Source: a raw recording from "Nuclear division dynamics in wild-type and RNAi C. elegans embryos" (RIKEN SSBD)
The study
A collection of 3D time-lapse recordings of early C. elegans embryos, either wild type (N2) or with one gene silenced by RNAi, made to measure nuclear division dynamics.

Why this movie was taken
It is one recording of many, and was not chosen for what it shows, so it may be uneventful. It shows one embryo after RNAi of ccdc-55 (C16C10.6); the collection has another recording of the same RNAi and several wild-type ones. Imaging is label-free DIC: there is no fluorescent marker, and grey relief reflects optical differences in the sample, not a particular molecule. The six panels are six focal planes of the same embryo, 3.5 µm apart, in reading order, so a nucleus can pass from one panel to the next. Anterior is not marked. There are 180 frames, 40 s apart, from 0 to 119.3 min; time since fertilisation is not recorded. The stated scale is 0.158 µm per pixel. Each frame was shrunk and divided by its median brightness, so overall brightness changes over time cannot be read. 141 frames are missing and black, leaving about 39 usable; events in the gaps cannot be seen or timed.

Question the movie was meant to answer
When and where do nuclei divide in an early embryo after ccdc-55 RNAi, and does this differ from wild type?

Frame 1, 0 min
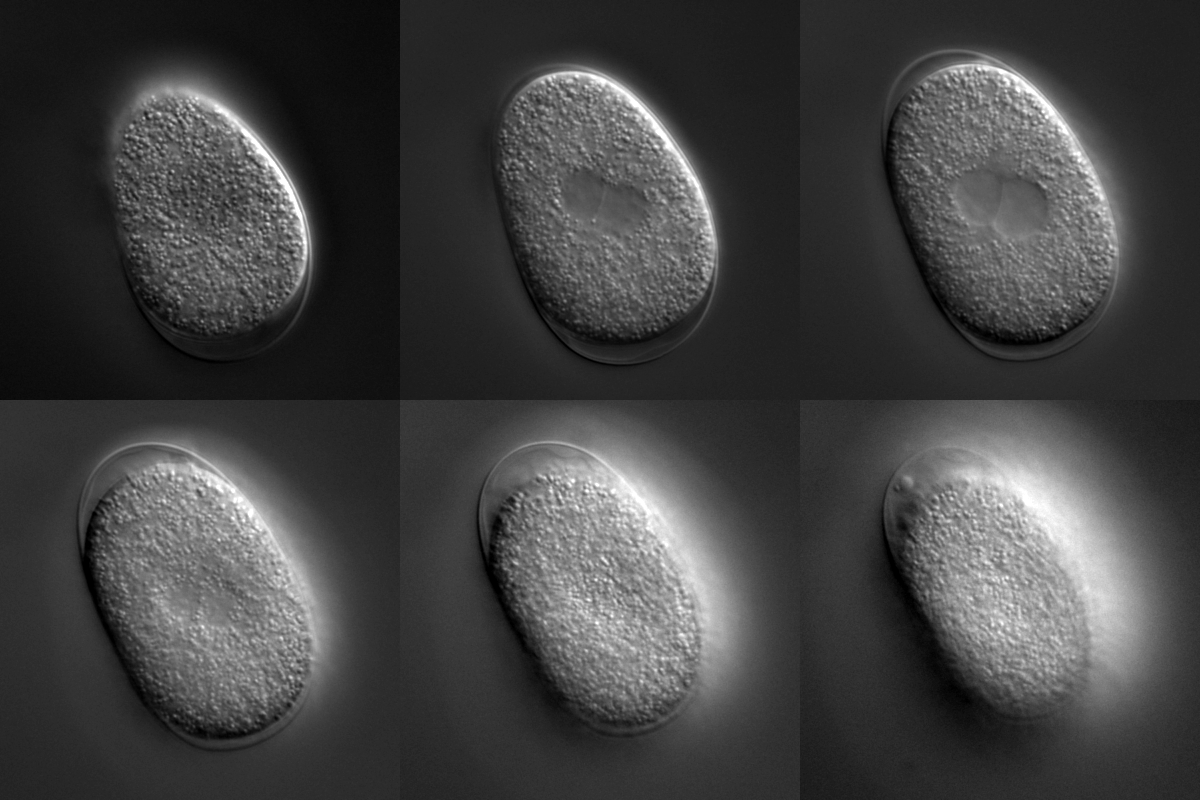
This is a one-cell C. elegans embryo, a zygote inside its eggshell, whose maternal and paternal pronuclei have met and are about to enter the first mitosis. In wild type, microtubules and dynein bring the pronuclei together; the paired pronuclei and their two centrosomes then move to the cell centre and rotate onto the long axis. Cortical polarity proteins (PARs) bias where force generators anchor dynein, and the stronger posterior pull displaces the spindle, so the first division gives a larger anterior AB and a smaller posterior P1, which divides later than AB. The experiment asks whether depleting ccdc-55, whose mammalian relative is linked to RNA splicing, alters where and when these divisions occur. Proteins already stored in the egg may outlast the RNAi, so effects may be mild.

Here the pronuclei lie pressed together near mid-length, two smooth, granule-free areas with a clear boundary between them, so their envelopes still appear intact. Yolk granules fill the surrounding cytoplasm, and no furrow is present. The boundary runs roughly along the long axis. Because centrosomes normally sit at the ends of that junction, rotation is probably well advanced, although DIC does not show them here. A small round body in the space under the shell at one end may be a polar body, which would suggest, without proving, that this end is anterior.

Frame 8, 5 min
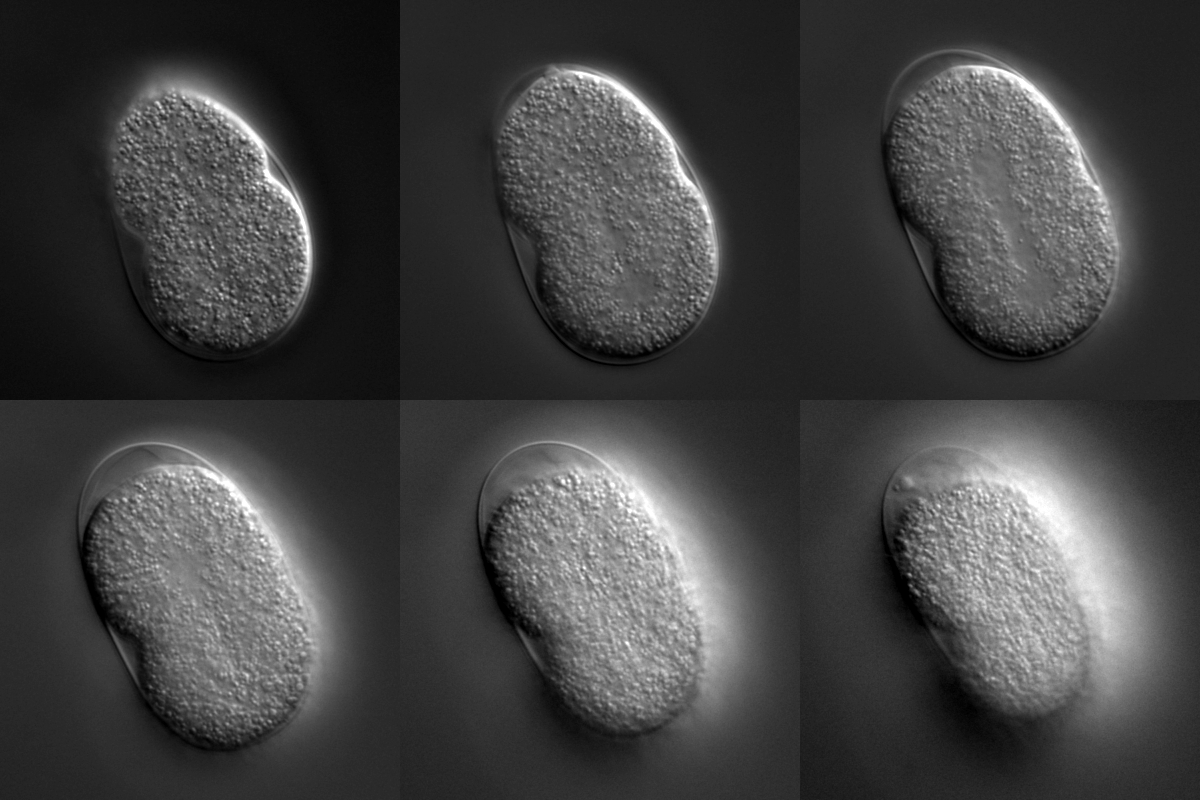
The zygote has gone through most of its first mitosis and has begun cytokinesis. Both pronuclei have disappeared as distinct bodies, so their envelopes broke down in the gap. In their place a granule-poor band runs along the long axis and widens toward the end away from the possible polar body. This is probably the late-anaphase spindle with its microtubule asters, which exclude yolk. Its orientation supports the earlier inference that rotation was nearly complete.

The cortex now folds inward on both flanks near mid-length. In other studies, spindle signals activate RhoA there, and actomyosin contraction drives the furrow. The cell also fills more of the shell at the end opposite the possible polar body, while gaps open beside the furrow.

The clear band reaches closer to that end, suggesting posterior displacement, but embryo tilt makes eventual daughter sizes uncertain. Completing these steps within five minutes looks compatible with wild-type timing, with no obvious ccdc-55 RNAi defect yet.

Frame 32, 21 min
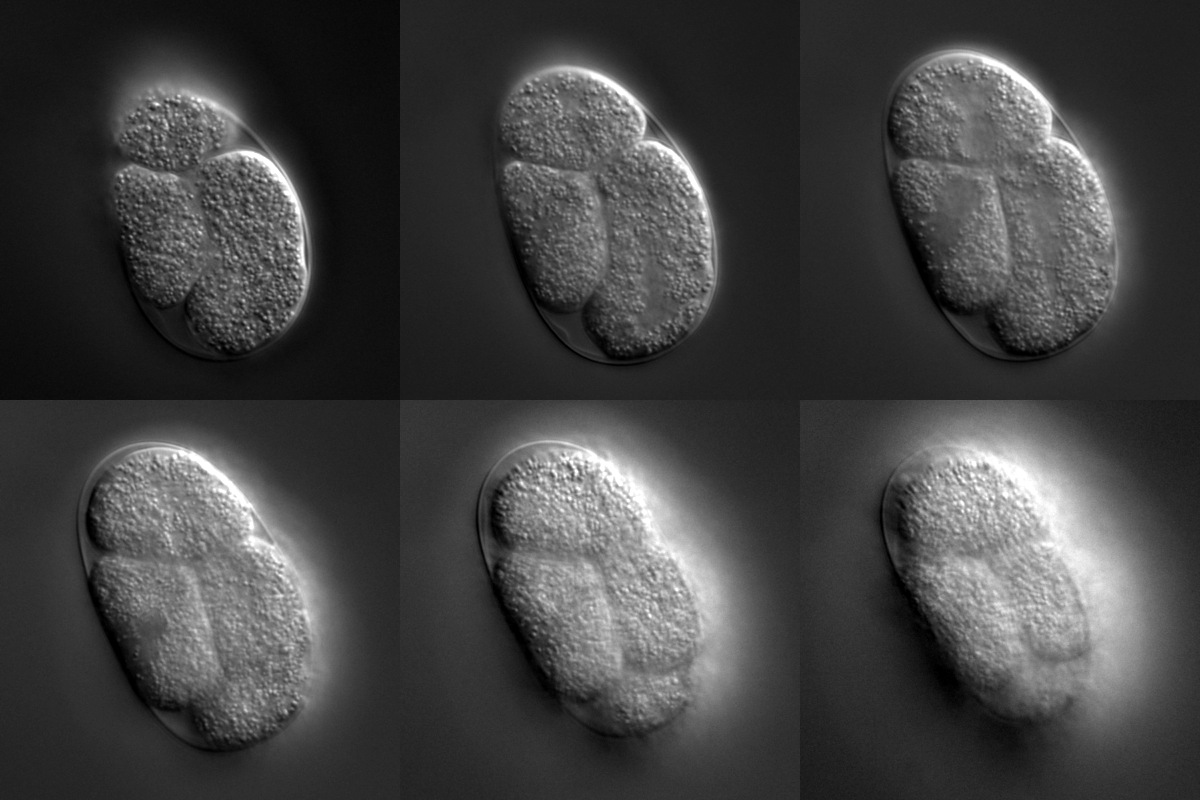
The embryo has passed through the two-cell stage and is now going from three cells to four: AB has divided and P1 is in cytokinesis. The first cleavage was complete by 9 min, with a small nucleus re-forming in each daughter and AB the larger, covering about 57% of the cell area in a middle plane. By 16 min both nuclei had swollen, and AB's outline was already softening. At 17 min AB's nucleus had gone while P1's stayed round and sharp, so AB entered mitosis first. In wild type, PAR polarity slows P1 through differences in cell-cycle regulators and checkpoint activity.

Two separate cells, one at the anterior end and one along a flank, are now ABa and ABp. Their clear, granule-poor patches may be reforming nuclei or spindle remnants. The elongated neighbour reaching the opposite end is P1. A granule-poor band along its length resembles a late-mitotic spindle and widens toward the far end. In deeper planes a boundary crosses this cell, while in upper planes its cytoplasm still looks continuous, suggesting a furrow advancing from one side to separate EMS from P2.

The larger, earlier-dividing AB at the polar-body end supports the polarity assignment. P1 cleaves about 16 minutes after the first furrow, against roughly 14 to 15 minutes in two wild-type embryos, too small a difference to read as a ccdc-55 RNAi effect.

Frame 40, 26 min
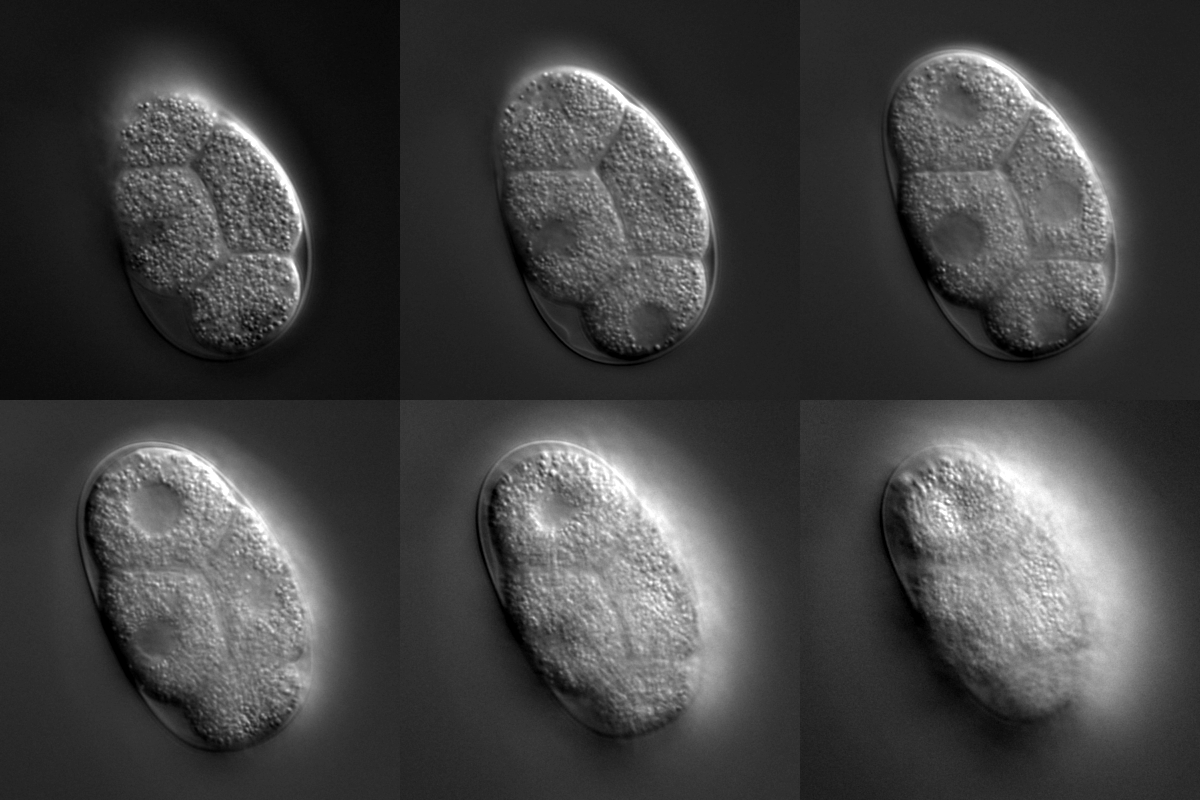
The embryo has reached the four-cell stage, and all four cells are now in interphase. P1's cytokinesis has finished: a continuous boundary separates EMS on the flank from P2 at the presumed posterior end, confirming the one-sided furrow inferred earlier. P2 looks smaller than EMS, as expected from an asymmetric, PAR-guided division, though tilt limits the comparison.

Each cell now holds one round, granule-free nucleus, so envelopes have re-formed around the segregated chromosomes and the nuclei have swollen by import. ABa's nucleus spans several planes and looks among the largest, consistent with an earlier start than P2's. The rounded mitotic cells have spread against one another along straight borders, probably as cortical tension fell and cadherin-based adhesion took over.

P2 touches both ABp and EMS but not ABa in these planes. In wild type, this arrangement lets P2 signal to ABp through Notch and to EMS through Wnt. Each cell has a single nucleus, so ccdc-55 RNAi has not visibly disrupted segregation or cytokinesis.

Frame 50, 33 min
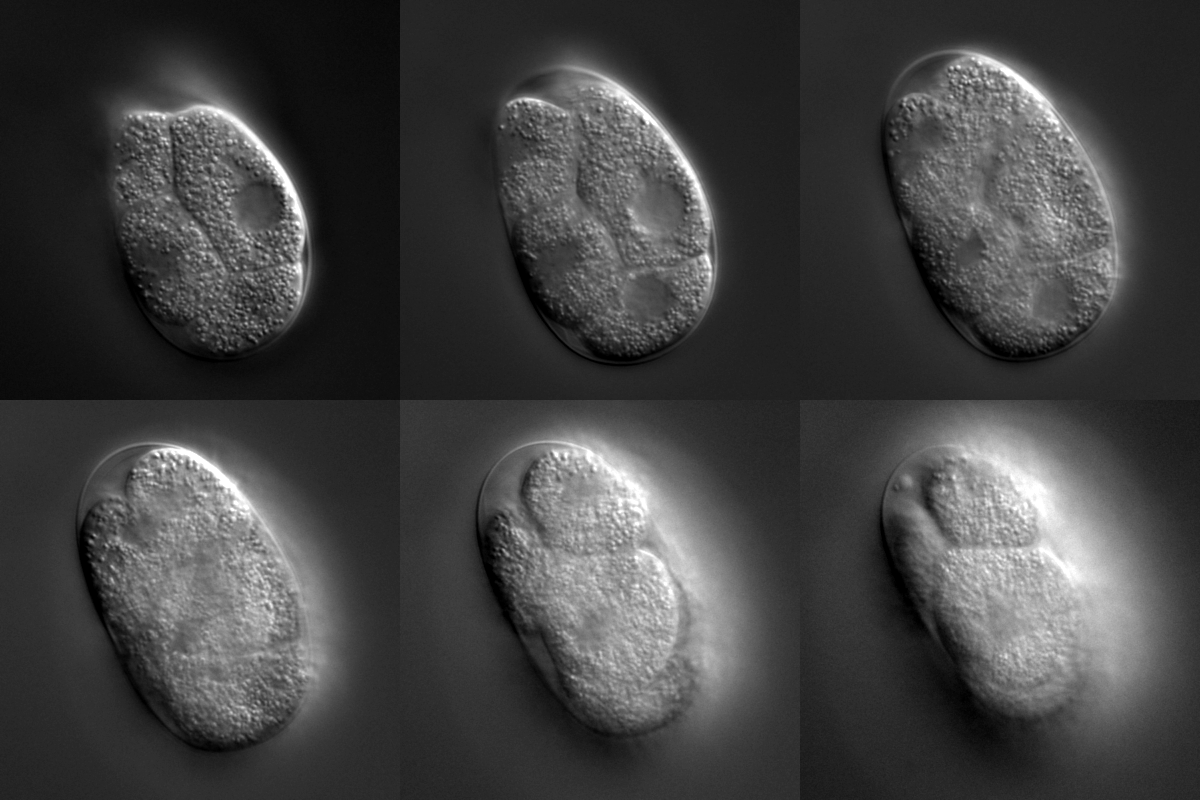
ABa and ABp have both divided in this gap, taking the embryo to six cells, while EMS and P2 have not. Each AB cell is now a pair split across the focal planes: one daughter of each lies along the flank opposite EMS in the upper planes, and two rounded cells meet at a clear border in the deepest planes. Their division axes therefore run largely through depth, as in the roughly left-right AB divisions of wild type. Indistinct clear patches and rounded outlines suggest recent cytokinesis, with nuclei probably still reforming.

EMS and P2 keep large, round, granule-free nuclei, so their envelopes appear intact. EMS's nucleus has moved into upper planes, and EMS now extends toward the anterior end, probably pushed by the dividing AB cells. The deep anterior daughter sits ahead of its sister, resembling wild-type skew, but handedness is uncertain because the viewing direction is unknown.

Synchronous AB division ahead of EMS and P2 is wild-type order, with no clear ccdc-55 RNAi defect.

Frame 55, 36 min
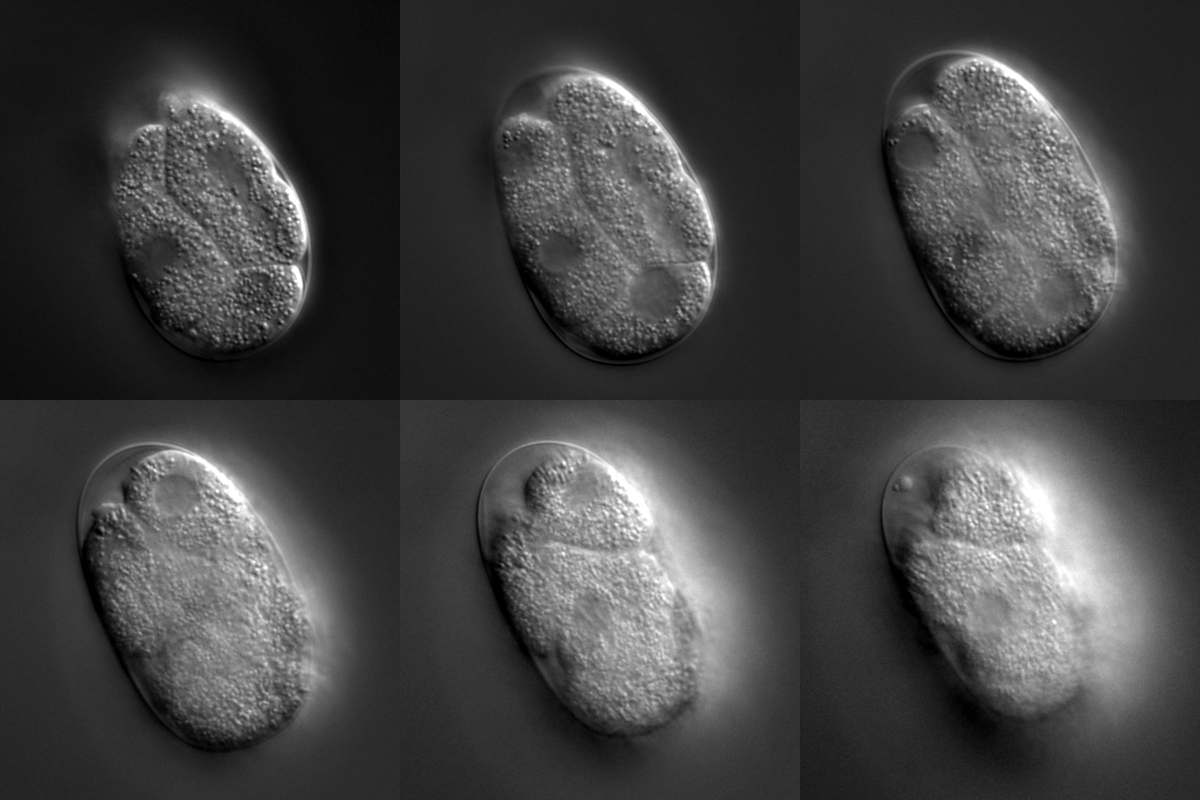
EMS has entered mitosis and is probably in anaphase or beginning cytokinesis, while the four AB daughters have returned to interphase. EMS's large round nucleus has gone, so its envelope broke down in the gap. A granule-poor band now runs along the cell, widening toward the anterior, as expected of a spindle with yolk-excluding asters. The outer cortex dips inward beside it, probably an early furrow, but no boundary yet separates MS from E.

The spindle lies roughly anterior-posterior. In wild type, Wnt and Src signals from P2 help rotate it onto this axis and make the daughter nearest P2 the gut precursor E; the contact seen here would allow that.

Each AB daughter now shows a compact, round nucleus, two in the upper planes and two deeper, confirming that both AB divisions segregated nuclei. P2 keeps its large intact nucleus. EMS dividing after the AB cells and before P2 is wild-type order, again with no clear ccdc-55 RNAi defect.

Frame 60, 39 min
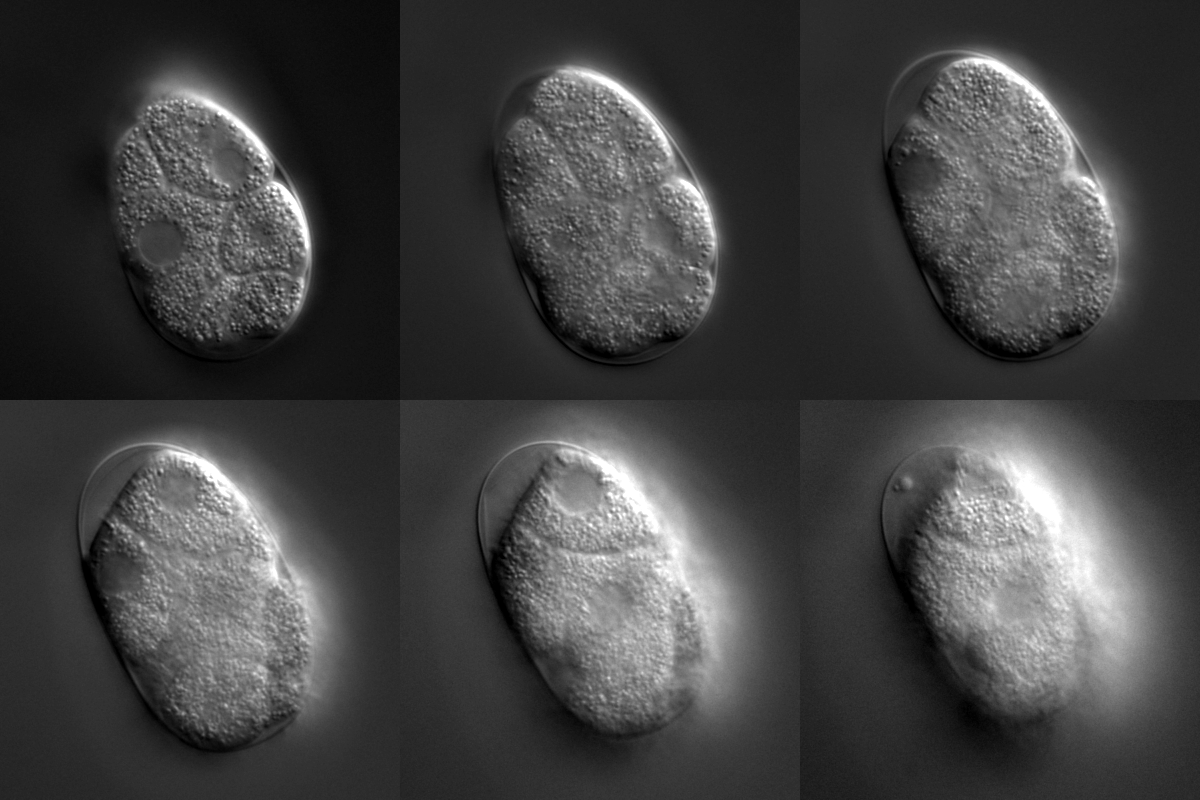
EMS has completed cytokinesis into two cells, and P2 has entered mitosis. The furrow seen earlier deepened first on the outer side. A continuous boundary now separates the anterior daughter, presumably MS, from the daughter next to P2, presumably E, confirming the early furrow. MS already has a round, granule-free nucleus, while E's clear area is less sharply outlined, so both are probably rebuilding their envelopes.

P2's large nucleus was still visible just under three minutes before this frame, and is now gone, so its envelope broke down within that time. Irregular granule-poor zones replace it, reaching into a deeper plane, where granules around one zone look radially arranged. That suggests a spindle aster, though the stage and axis are uncertain, and C and P3 are not yet separated.

The AB daughters keep interphase nuclei, and the anterior ones have flattened against their neighbours, probably through relaxing tension and adhesion. P2 following EMS by minutes is wild-type order, again with no clear ccdc-55 RNAi defect.

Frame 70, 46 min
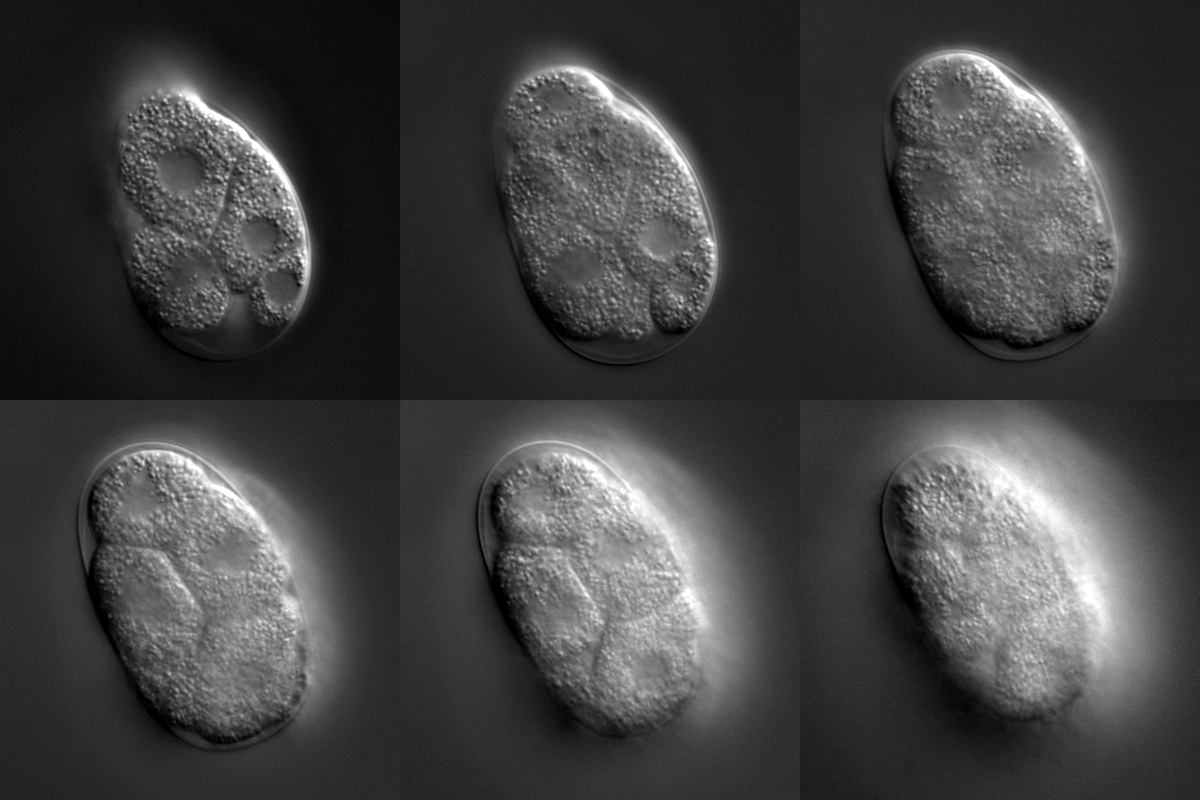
P2 has finished its division, bringing the embryo to the eight-cell stage, and the AB cells are already entering their next mitosis. At the posterior end, a small cell with its own small round nucleus now sits beside presumed E; this is probably P3. A larger cell with a sharp nucleus fills the deepest posterior planes and is probably C, so P2's daughters lie at different depths, though the 7-minute gap prevents direct tracing. Their unequal sizes fit another PAR-guided division, which in wild type concentrates germline factors such as PIE-1 and P granules in P3.

The sharp nuclei belong to presumed MS, E, P3 and C. In several AB cells they are soft or lost: the large posterior flank cell, across a deep cleft from P3, holds an irregular clear zone, and a rounded cell on the same flank has no distinct nucleus in deeper planes. Envelope breakdown has therefore probably begun in some AB cells.

MS, E and P3 now occupy the upper planes while C lies deep, so the embryo has probably rolled to show its ventral side, and an anterior cell fills the former space under the shell. P2 dividing before the next AB cleavage is wild-type order.

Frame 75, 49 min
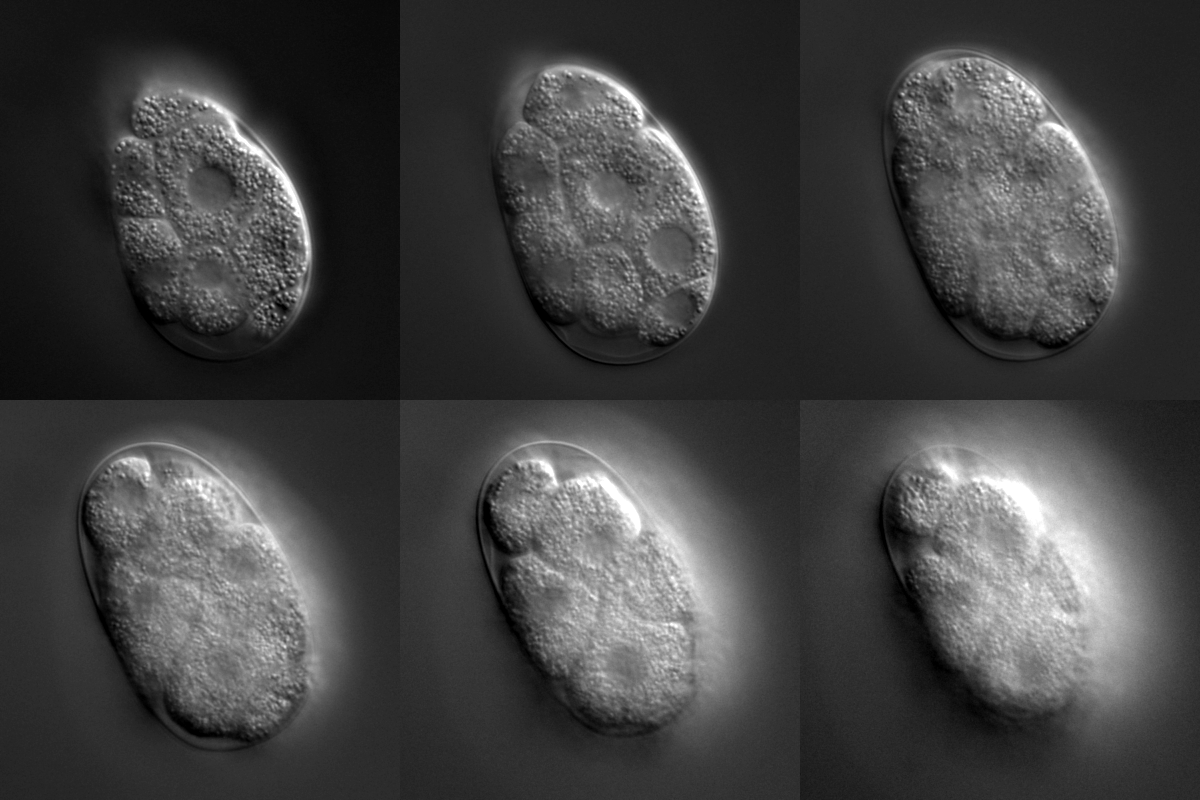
The AB cells have gone through their third synchronous round of division, probably taking the embryo to twelve cells: eight AB descendants plus MS, E, C and P3. Just before this, the posterior flank AB cell's clear zone had stretched into a band, as expected of a spindle. New borders now separate smaller cells along that flank, and deep clefts part rounded cells at the anterior end. Their clear patches are blurred, as expected when nuclei are reforming after cytokinesis, although not every sister pair can be traced.

Presumed MS, E, P3 and C keep round, sharply outlined nuclei, so they remain in interphase. MS has shifted inward from the flank, probably pushed by the dividing AB cells, while rounding has opened fluid spaces under the shell.

About 15 minutes separate these AB rounds, roughly wild-type, as is AB dividing before MS and E; no ccdc-55 RNAi delay is evident.

